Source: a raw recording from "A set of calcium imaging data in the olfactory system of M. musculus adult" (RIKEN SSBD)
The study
In vivo two-photon GCaMP imaging of sensory neuron cell bodies, their axon terminals in glomeruli, and mitral/tufted (M/T) cells. The collection was made to compare activity during nasal airflow and during odors at several dilutions; narrow strips are scanned fast to follow single sniff cycles.

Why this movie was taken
It is one odor trial in a living, tracheotomized mouse. GCaMP3 (brighter when calcium rises) is in olfactory bulb M/T cells, inferred to be dendrites in glomeruli. Odor: acetophenone 1:100 (from the file label), for 12 s; artificial sniffing, one cycle per 0.6 s (inferred). Stimulus times are not recorded; onset is inferred at about 55 s, so offset would be near 67 s. Both panels show the same 509 x 24 µm strip. Top: gray fluorescence. Bottom: dF/F against the mean of 48-53 s, blurred: black no change, red +30%, yellow +80%, white +150% or more, blue -25%, cyan -50%. 264 frames, 0.106 s apart, each the mean of 3 scans, cover 48.0-75.9 s of an 81 s recording. No motion or bleaching correction, so drift can mimic signal; there are no breathing traces.

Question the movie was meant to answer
Does calcium signal in this strip change around the odor exposure or with the sniff cycle, and if so where, when and in which direction?

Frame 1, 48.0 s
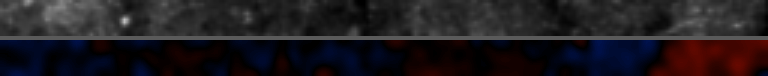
Mitral and tufted cells, the output neurons of the olfactory bulb, fill this strip, probably with the apical tufts they send into glomeruli. In each glomerulus, axons of sensory neurons sharing one odorant receptor release glutamate onto these tufts, while periglomerular and short-axon cells shape the response, largely by inhibition. Depolarization and spikes let calcium into the dendrites, and GCaMP3 reports it with a lag of tenths of a second. In other work, airflow alone can drive sensory neurons mechanically [PMC8007577], so glomeruli may pulse with each sniff before any odor arrives. The trial asks whether acetophenone adds excitation, suppresses the cells or alters that rhythm, and in which glomeruli.

About 7 s before the inferred odor onset, the cells are near baseline. Resting fluorescence shows fine neuropil texture in patches separated by darker gaps, plausibly neighbouring glomeruli. One territory at an end of the strip, roughly 80 µm wide and so glomerulus-sized, sits only about 7 to 10% above its own mean, while the adjacent territory is about 4% below. The coherent rise may come from dendrites sharing input, but one frame cannot separate this from spontaneous activity or tissue drift. Elsewhere, the weak mottling is probably noise.

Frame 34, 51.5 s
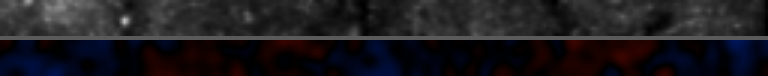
Mitral and tufted dendrites stay near their resting calcium level, but some already follow the artificial sniff faintly, before any odor. In the leading end territory (the far end from the one raised at 48.0 s) and in the mid-strip territory, calcium swings by about 2 to 3% from trough to peak at the 0.6 s sniff period, too little to see in single frames. The leading tufts peak roughly 0.14 s after the mid-strip tufts, as expected if airflow alone drives sensory neurons mechanically and each glomerulus has its own preferred phase. The tissue also moves slightly at this pace, by 0.1 to 0.2 µm, so motion could add to signals this small, although it would not easily give neighbours different phases.

The 7 to 10% elevation at the other end is gone by 48.4 s and does not return; that territory shows no sniff rhythm, so a spontaneous burst or a momentary focus shift is more likely there. The territory next to it is raised by only 3 to 5% around 51.0 to 51.5 s, within ordinary flicker. These seconds belong to the reference period, so values near zero do not mean silence: ongoing activity is built into the baseline.

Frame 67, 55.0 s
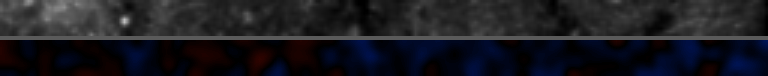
Mitral and tufted dendrites show no odor response by 55.0 s, the inferred onset, and the weak airflow rhythm continues in three territories. Calcium in the leading, mid-strip and intervening dendrites swings by about 2 to 3% from trough to peak at the 0.6 s sniff period. Each keeps its own phase: the dendrites between the two territories peak about 0.19 s before mid-strip, and the leading tufts about 0.13 s after it. A single field-wide artifact would not produce this sequence, which suits glomeruli whose sensory neurons differ in how they respond to air pressure. Tissue movement of up to 0.2 µm at the same pace could still distort signals this small.

Apart from this rhythm the cells are flat. Around 53.5 s the dendrites at one end of the strip are about 2% above baseline and those further along about 1 to 4% below, no more than ordinary fluctuation, so there is no sign of a spontaneous rise or of suppression before the odor. The two territories at the far end show no sniff rhythm, only slower irregular flicker, so airflow does not engage every glomerulus here equally.

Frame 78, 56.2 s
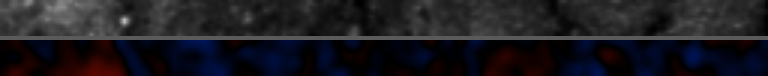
Mitral and tufted dendrites still show no odor response about a second after the inferred onset; every territory stays within a few percent of baseline. The far-end dendrites rise to only about 3% at 55.4 to 55.8 s and slip back, and the opposite end moves from about -3% to +2% by 56.2 s. Both are no larger than the fluctuations of the preceding seconds, so they need no spread of activity from one glomerulus to another. A thin oblique process in the far-end territory lies at a dark border, so slight focus changes may contribute there.

The silence is informative about timing. In three repeat trials of the same strip the same leading territory has already fired by 55.2 to 55.3 s, whereas here it has not fired by 56.2 s. The tufts were probably not yet receiving odor: in this trial the stimulus seems to arrive about a second later relative to the recording, so 55 s is likely too early an onset estimate. The interval is too short to test the faint airflow rhythm.

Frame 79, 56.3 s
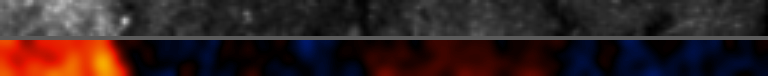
Mitral and tufted dendrites of one territory now fire up together, the first strong candidate for an odor response. In a single 0.1 s step their calcium signal climbs from about 2% to roughly 30 to 55% above baseline across some 80 µm. The rise stops abruptly beside the bright, compact spot, as expected if these tufts share one glomerulus and receive a synchronized volley from sensory axons, probably amplified by excitation among the tufts. The same neuropil texture brightens in place, so a focus shift is unlikely to explain it.

Dendrites just across the border stay near baseline, arguing against a field-wide artifact; their weak dips are too small to show lateral inhibition. A mid-strip territory of roughly 120 µm rises by only about 6%. The 1.3 s after the inferred onset is probably not a neural delay: in three repeat trials the same territory fires first at 55.2 to 55.3 s, so the odor most likely reached this mouse's nose about a second later in this trial. Whether the response follows the sniff needs later cycles.

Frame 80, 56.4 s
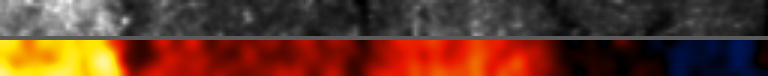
Excitation of the mitral and tufted cells now spreads beyond the first glomerular territory, each responding part of the strip with its own strength. The leading territory's dendrites climb from about 30-55% to roughly 65-100% above baseline in 0.1 s, so calcium is still entering or GCaMP3 is still catching up. Mid-strip tufts jump from about 6% to 25-45% across the same 120 µm, their bright processes brightening in place. Dendrites between these two territories, near baseline a frame ago, gain some 15-25%; this may be weak input of their own or out-of-focus glow from active neighbours.

All could be answering one odor-laden inhalation, with the more strongly driven glomerulus crossing threshold first, though a weaker signal also becomes detectable later. The far end stays near baseline or slightly low, arguing against a field-wide artifact. Its dip of about 5% is no larger than earlier flicker, so inhibition remains unproven. The earlier quiet across the border was thus partly a delay.

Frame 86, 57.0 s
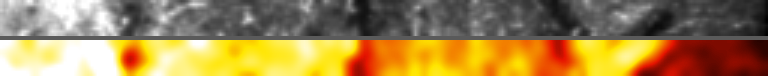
Mitral and tufted dendrites in at least four territories are now strongly excited, each with its own time course. Those between the leading and mid-strip territories climb from about 20% to 85-100% above baseline by 56.6-56.7 s, overtaking mid-strip, then plateau. I had suggested weak input or glow there; they clearly have strong, later input of their own. Dendrites before the oblique dark gap rise from baseline to about 80-90% by 56.7-56.8 s, while those beyond it gain only 10-25%, erasing their dip.

The staggered onsets probably reflect receptor sensitivity and local circuits, since one inhalation reaches all these glomeruli through their axons.

Mid-strip tufts peak at 56.5-56.6 s, sag to roughly 35-45% by 56.8 s, then rebound to 55-75% by 57.0 s, about one sniff after their first rise. This is the first hint of sniff-following, with inhibition perhaps cutting each burst short. Neighbours hold steady, so field-wide motion is unlikely; sustained firing or slow GCaMP3 decay could hide their rhythm.

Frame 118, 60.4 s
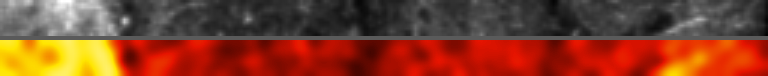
Mitral and tufted cells settle into sniff-paced pulsing while they diverge in how long they stay excited. Mid-strip tufts fire a burst every 0.6 s, peaking at about 70% above baseline in the first cycles and 55% by 60 s, with troughs falling from about 40% to 25%. The leading tufts pulse in step, on excitation that eases from about 130% to 80-120%.

Dendrites next to the leading territory fall from about 94% at 57.5 s to 20% by 60.4 s, and those before the oblique gap from about 80% to 26%. Over several sniffs this decline is slower than GCaMP3's own dimming, so the drive is probably weakening through receptor adaptation and local or presynaptic inhibition. In other work, strong odor makes glutamate release onto some glomeruli adapt quickly [PMC8059884]. The dendrites beside the leading territory still pulse as they decline, but peak nearly half a cycle after mid-strip.

The far-end dendrites respond late, reaching nearly 60% at 58.0 s and then swinging between about 30 and 50%, also opposed to mid-strip. The same opposition appears in repeat trials, so it is probably a real difference in phase. Opposite trends argue against bleaching or fading odor alone.

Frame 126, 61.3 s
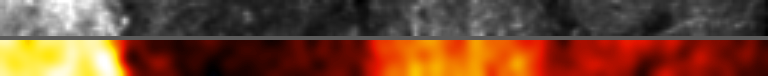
Mitral and tufted cells keep pulsing at the pace of artificial sniffing, in two opposing phases. Mid-strip tufts climb from about 25% to 50% above baseline at 60.7 s, sink to 22% at 61.0 s, and peak again at 51% at 61.3 s, one 0.6 s cycle later. The leading tufts swing with them, between about 83 and 114%, on sustained excitation.

Dendrites next to the leading territory, and those at the far end, do the reverse: they dim to about 12% and 20% at 60.7 s, recover to 17% and 26% by 60.9 s and dim again, while trending downward. Each inhalation probably delivers a volley of sensory input, with glomeruli differing in delay; inhibition from active neighbours could also produce the opposition.

Tissue motion is too weak to be the main source. The tissue moves by about 0.2 µm or less, partly at a faster rhythm near 2.6 per second that is probably the mouse's own breathing through the trachea, and the calcium signals do not follow that faster rhythm. Mid-strip texture brightens in place. The oblique process does fade and sharpen, so some focus change may add to the far-end swings.

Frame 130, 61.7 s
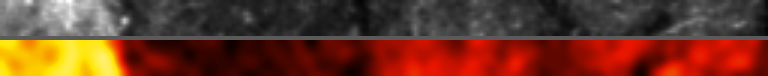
Mitral and tufted cells pass through the falling half of one sniff cycle in two territories while the opposing groups rise. Mid-strip tufts drop from about 51% above baseline to 24% within 0.3 s, then level off, as if the last volley of sensory input has ended and calcium is being cleared. The leading tufts lose a similar amount but stay near 80%, so their rhythm rides on excitation that outlasts each sniff. The fall is fast but possible for GCaMP3, whose decay took about 0.2 s in beating heart cells [PMC4630588].

Far-end dendrites climb from about 16% to 26% by 61.7 s. The oblique process leads, brightening by 61.5 s while the neuropil around it keeps rising. This staggered order fits delayed input or release from inhibition, but the process also sharpens in the resting texture, so a focus change may add to it.

Dendrites next to the leading territory gain only about 3%, reaching 11% at 61.6 s. Small as it is, this bump falls on the same opposing beat they have kept since 57 s, so these dendrites still answer each sniff late although their response has largely faded.

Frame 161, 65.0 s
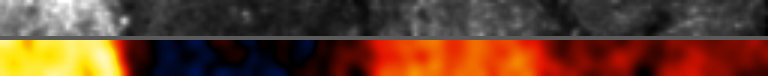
Mitral and tufted cells of neighbouring glomeruli now separate into those that keep answering every sniff and one group whose response ends while the odor is still on. Mid-strip tufts pulse at each 0.6 s cycle between about 20 and 50% above baseline, and the leading tufts between about 70 and 105%. The height of these pulses hardly changes, so receptor adaptation in these two glomeruli has nearly run its course.

Dendrites next to the leading territory lose their last 10% and reach baseline by about 63 s, averaging 0% afterwards with patches a few percent low. Adaptation of their receptors plus inhibition could explain it. In other work, suppressed mitral and tufted calcium usually goes with reduced glutamate input [PMC8059884], so the sensory drive itself may have fallen. No clear suppression below baseline is present yet.

Far-end dendrites surge to 45-50% at 62.1, 62.7 and 64.0 s with troughs near 25% between, mostly opposed to mid-strip, then sink to about 18% by 65.0 s. The rhythm is probably neural, but this surge is absent from three repeat trials and the oblique process sharpens with it, so a passing focus shift may have enlarged it.

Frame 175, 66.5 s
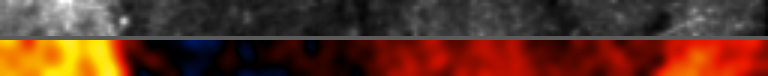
Mitral and tufted cells keep following the artificial sniff, with no sign that the odor drive has ended. Mid-strip tufts fall from about 44% above baseline to 24% by 65.2 s, recover to 48% at 65.5 s, drop to 22% by 65.8 s, peak again at 47% at 66.0 s and reach 19% at 66.5 s. The leading tufts swing with them between about 67 and 100%, so each inhalation adds a burst to excitation that does not clear between sniffs.

Far-end dendrites move the other way: they are slightly higher in the mid-strip lows at 65.2 and 65.7 s, then climb to about 35% at 66.5 s. Delayed input or release from inhibition fits. The oblique process and nearby spots also change sharpness, so focus changes may exaggerate the far-end swings.

Dendrites beside the leading territory stay within about 2% of baseline, with only a trace of the opposing rhythm, half a percent or so in size. Their drive is almost gone; suppression remains unproven.

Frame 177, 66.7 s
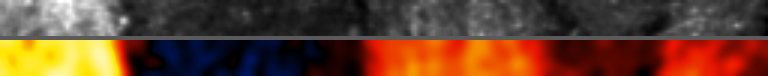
Mitral and tufted cells receive another volley of sniff-paced excitation, so the odor drive has not visibly weakened just before its inferred end. Mid-strip tufts more than double from about 19% to 46% above baseline within 0.2 s, with their bright processes brightening in place up to the dark gap at the border. Leading tufts rise with them, from about 67% to 95%. This high comes two 0.6 s cycles after the one at 65.5 s and nine after 61.3 s, so the dendrites have kept their phase through the exposure.

The opposing groups fall: far-end dendrites ease from about 35% to 27%, and those before the oblique gap from about 14% to 10%. Beside the leading territory, calcium slips from about 1% above baseline to 2% below as both active neighbours rise. That timing fits lateral inhibition, or the tail of this territory's own late-phase rhythm, but the change is too small to decide.

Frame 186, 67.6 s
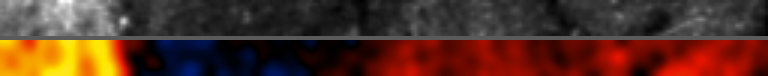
Mitral and tufted cells get one more sniff-paced volley around the inferred odor offset, so the drive is still present. Mid-strip tufts sink from about 46% above baseline to 23% by 67.0 s, return to 41% at 67.3 s, one 0.6 s cycle after the last high, then drop to 16% by 67.6 s. That trough is only a few percent below earlier ones near 20%, too little to mark the end of the odor. Because the first strong response came 1.3 s after the inferred onset, and about a second later than in three repeat trials, the odor in this trial probably lasts until about 68 s.

The leading tufts follow the same rhythm, regaining about 98% and easing to 67%, so their excitation persists. Far-end dendrites slip from about 27-30% to 22%, without the strong opposing rise seen at 66.5 s; weaker delayed input or a focus shift could explain this.

Beside the leading territory, calcium stays 1 to 2% below baseline as both active groups fall at 67.5-67.6 s, which weakens my suggestion of sniff-timed lateral inhibition.

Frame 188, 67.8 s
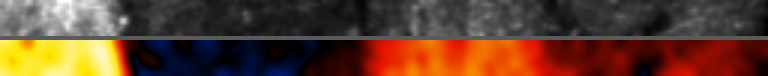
Mitral and tufted cells receive another full sniff-paced volley about 0.8 s after the inferred odor offset, so the odor drive has not stopped. Mid-strip tufts climb from 16% above baseline through 25% to 44% in 0.2 s, nearing the high expected one 0.6 s cycle after 67.3 s. Their texture brightens in place between the same two borders, as expected if the tufts share axonal input. Leading tufts rise with them, from about 67% to 97%.

The timing now makes sense as a shifted stimulus: the first strong response came 1.3 s after the inferred onset and about a second later than in three repeat trials, so a 12 s odor would still be reaching the receptors. Airflow alone cannot account for a volley this large, since before the odor it moved mid-strip calcium by only about 3%.

Far-end dendrites ease to about 16%, keeping their opposing phase, though focus changes could contribute. Beside the leading territory, calcium stays about 2% below baseline as both active neighbours rise, further weakening sniff-timed lateral inhibition.

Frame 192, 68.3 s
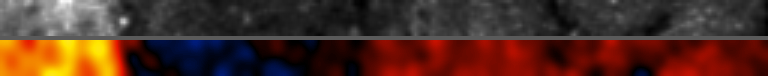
Mitral and tufted cells finish this sniff-paced burst on schedule. Mid-strip tufts hold near their peak at 42% above baseline to 67.9 s, ease to 32% at 68.0 s and 23% by 68.2 s, and reach 16% by 68.3 s, one cycle after the trough at 67.6 s and equally deep. Their processes dim in place, consistent with calcium clearance between volleys.

The leading tufts sink with them, from about 97% to 60%, somewhat below the recent troughs near 67%. Their sustained excitation may be starting to wane, but one cycle cannot show that.

Far-end dendrites stay near 15 to 18%, without the strong opposing rise of 66.5 s; their delayed input has probably weakened, or their focus has shifted. The dendrites beside the leading territory stay about 2% below baseline while both active groups fall, so they are not tracking that rhythm. Since the odor in this trial probably began about 56 s, its 12 s end is due about now; whether mid-strip tufts rise again within 0.2 s is the test.

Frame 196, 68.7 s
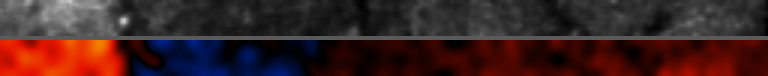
Mitral and tufted cells miss their expected volley, the first good sign that the odor drive has ended. Mid-strip tufts should have peaked near 68.4-68.5 s, one cycle after 67.8-67.9 s. Instead they hold near 16% above baseline, perhaps on a faint residual input, then sink to about 6% by 68.7 s, below every recent trough.

The leading tufts lose their rebound too, dimming steadily from about 60% to 35%, a pace plausible for calcium clearance and GCaMP3 decay without new input. Far-end dendrites slip to about 12%. The missed beat comes about 12 s after the first strong response. In three repeat trials the response starts and misses its beat about a second earlier, again 12 s apart, so the pause follows the end of the odor rather than a random lapse.

Dendrites beside the leading territory sink from about 2% to 3% below baseline. If sniffing continued, the lost beat argues against airflow alone, and tissue motion, as the main source of the pulses.

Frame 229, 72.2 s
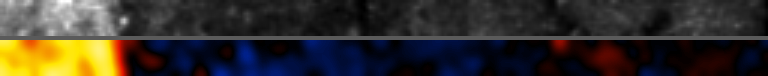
Mitral and tufted cells of the leading territory go back to pulsing after the odor drive ends, while the other groups return toward baseline. The leading tufts bottom out near 25% above baseline at 68.9 s, then jump to 68% at 69.1 s and pulse every 0.6 s between about 50 and 80-85% through 72.2 s. These pulses fall on the same beat as during the odor, so sniffing never stopped. Before the odor, airflow moved these tufts by only about 3%, so airflow alone is not enough. Residual odor exciting a very sensitive glomerulus, or sensory neurons recovering from block, could drive them. The pause and return appear in all three repeat trials. A classical off-response fits less well: in mice, cells excited after an odor are mostly not those excited during it [PMC13066794].

Mid-strip tufts lose their strong rhythm, sinking to about 2-5% below baseline; a swing of about 2% remains, much as before the odor. Because sniffing goes on, their large pulses depended on odor, not motion.

Dendrites beside the leading territory step down to 5% below baseline by 69 s and lie still, losing even their pre-odor rhythm. This supports suppression of their ongoing activity. Far-end dendrites decline to 10% by 70 s and to baseline by 72 s.

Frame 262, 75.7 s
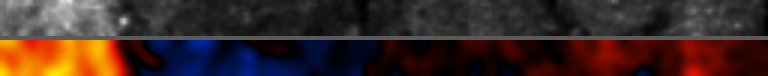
Mitral and tufted cells of the leading territory slowly wind down their post-odor pulsing, yet still answer each sniff seven to eight seconds after the odor drive ended. Their tufts keep the 0.6 s beat while peaks fall from about 76% above baseline at 72.7 s to 55% by 75.7 s and troughs from about 45% to 30%, inside an unchanged border. Because the decline takes seconds rather than GCaMP3's sub-second dimming, input or firing is probably tapering, as expected if residual odor clears or the receptors recover.

Mid-strip tufts recover from a faint dip to baseline. Dendrites beside the leading territory stay about 5% below baseline, without the small rhythm they had before the odor. The dip neither deepens nor pulses with the active neighbour, so it is not glow or sniff-by-sniff inhibition. It stepped down with the missed beat, which slow bleaching would not do, so lasting suppression or lost ongoing input is likelier. In other work, glomeruli excited by an odor are often suppressed after it [PMC13066794].

Dendrites before the oblique gap rise to about 15-18% around 73 s, return to baseline by 74 s and rise again; far-end dendrites peak separately near 18% at 73.8 s. These slow changes follow no sniff rhythm, and shifting gap edges suggest focus changes contribute.

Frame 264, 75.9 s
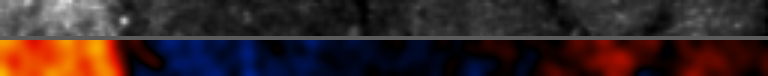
Mitral and tufted cells of the leading territory remain excited as the movie ends, nearly eight seconds after the missed beat that marked the end of the odor drive. Their tufts ease from about 55% to 47% above baseline, the start of the falling half of another sniff cycle rather than the end of the response. Input or firing continues there, most simply from residual odor on sensitive receptors.

Mid-strip tufts slip from barely positive to baseline, and far-end dendrites from about 12% to 8%, while those before the oblique gap hold near 12%. These are flicker-sized changes. The dendrites beside the leading territory lie still at 5% below baseline.

Overall, the trial shows a faint airflow rhythm before odor, strong excitation from about 56.3 s that is sniff-paced in two opposing phases, a missed beat about 12 s later, and sniff-paced excitation outlasting the odor only in the leading territory. The steady dip beside it supports suppression of ongoing activity, by a mechanism this movie cannot show.

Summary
Sensory axons excite mitral and tufted dendrites in glomeruli, local interneurons shape the response, and GCaMP3 reports the resulting calcium with a lag. From 48.0 to 56.2 s the dendrites stay within a few percent of baseline, but the leading, mid-strip and intervening territories already swing by about 2 to 3% at the 0.6 s sniff period, each with its own phase. At 56.3 s the leading territory rises abruptly to 30-55% above baseline. Mid-strip tufts and the dendrites between them follow at 56.4 s, those before the oblique gap from 56.5 s, and the far end by 57-58 s. The leading tufts reach about 140% and stay high, while the dendrites beside them fall from over 100% to 20% by 60.4 s and baseline by 63 s. Mid-strip tufts pulse every 0.6 s, from peaks near 70% early to a range of about 20-50% until 67.9 s, then miss a beat near 68.4 s and reach baseline by 69 s. The leading territory dims to 25% at 68.9 s, then resumes sniff-paced pulses of about 50-85% that fade to 30-55% by the end.

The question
Answered for this strip. Calcium clearly rises around the odor exposure, in territories with borders that hold in place. Onset at 56.3 s is about a second later than in three repeat trials, as is the missed beat, so the odor probably arrived later in this trial, at about 56 to 68 s. The sniff rhythm is strong mid-strip and in the leading tufts, and opposed by nearly half a cycle beside the leading territory and at the far end. Tissue motion cannot be its main source: the tissue moves by only about 0.2 µm or less, and after the odor mid-strip falls back to a swing of about 2% while the leading tufts show that sniffing continues. A faint rhythm driven by airflow precedes the odor. The only lasting decrease is a 5% step beside the leading territory at odor offset. Its phase within the sniff is unknown without airflow traces, and one odor at one dilution cannot establish specificity.

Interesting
1. The leading territory misses a beat at offset, then pulses with each sniff to the end (68.9-75.9 s), in all four trials. Airflow alone moved it by only 3% before. Residual odor, or sensory neurons recovering from block, could drive it. I am confident of the pulses, not their cause. Test: measure odor with a photoionization detector, vary the dilution, and image sensory axon terminals.

2. The adjacent dendrites respond strongly but briefly (56.4-63 s). At offset they step to 5% below baseline and lose the small airflow rhythm they had before, in all four trials. This favours suppression of ongoing activity over bleaching, with moderate confidence. Test: compare axon input with dendritic output, block GABA receptors locally, and include no-odor trials.

3. Territories change their sniff phase when odor arrives: the adjacent dendrites peak about 0.17 s before mid-strip in air but 0.28 s after it in odor, while leading and mid-strip tufts become synchronous. Delayed input or release from inhibition could do this. The pattern repeats in other trials, but the air rhythm is so small that slight motion may distort it. Test: add a calcium-insensitive red marker, record airflow, change the sniff rate, and average many cycles.

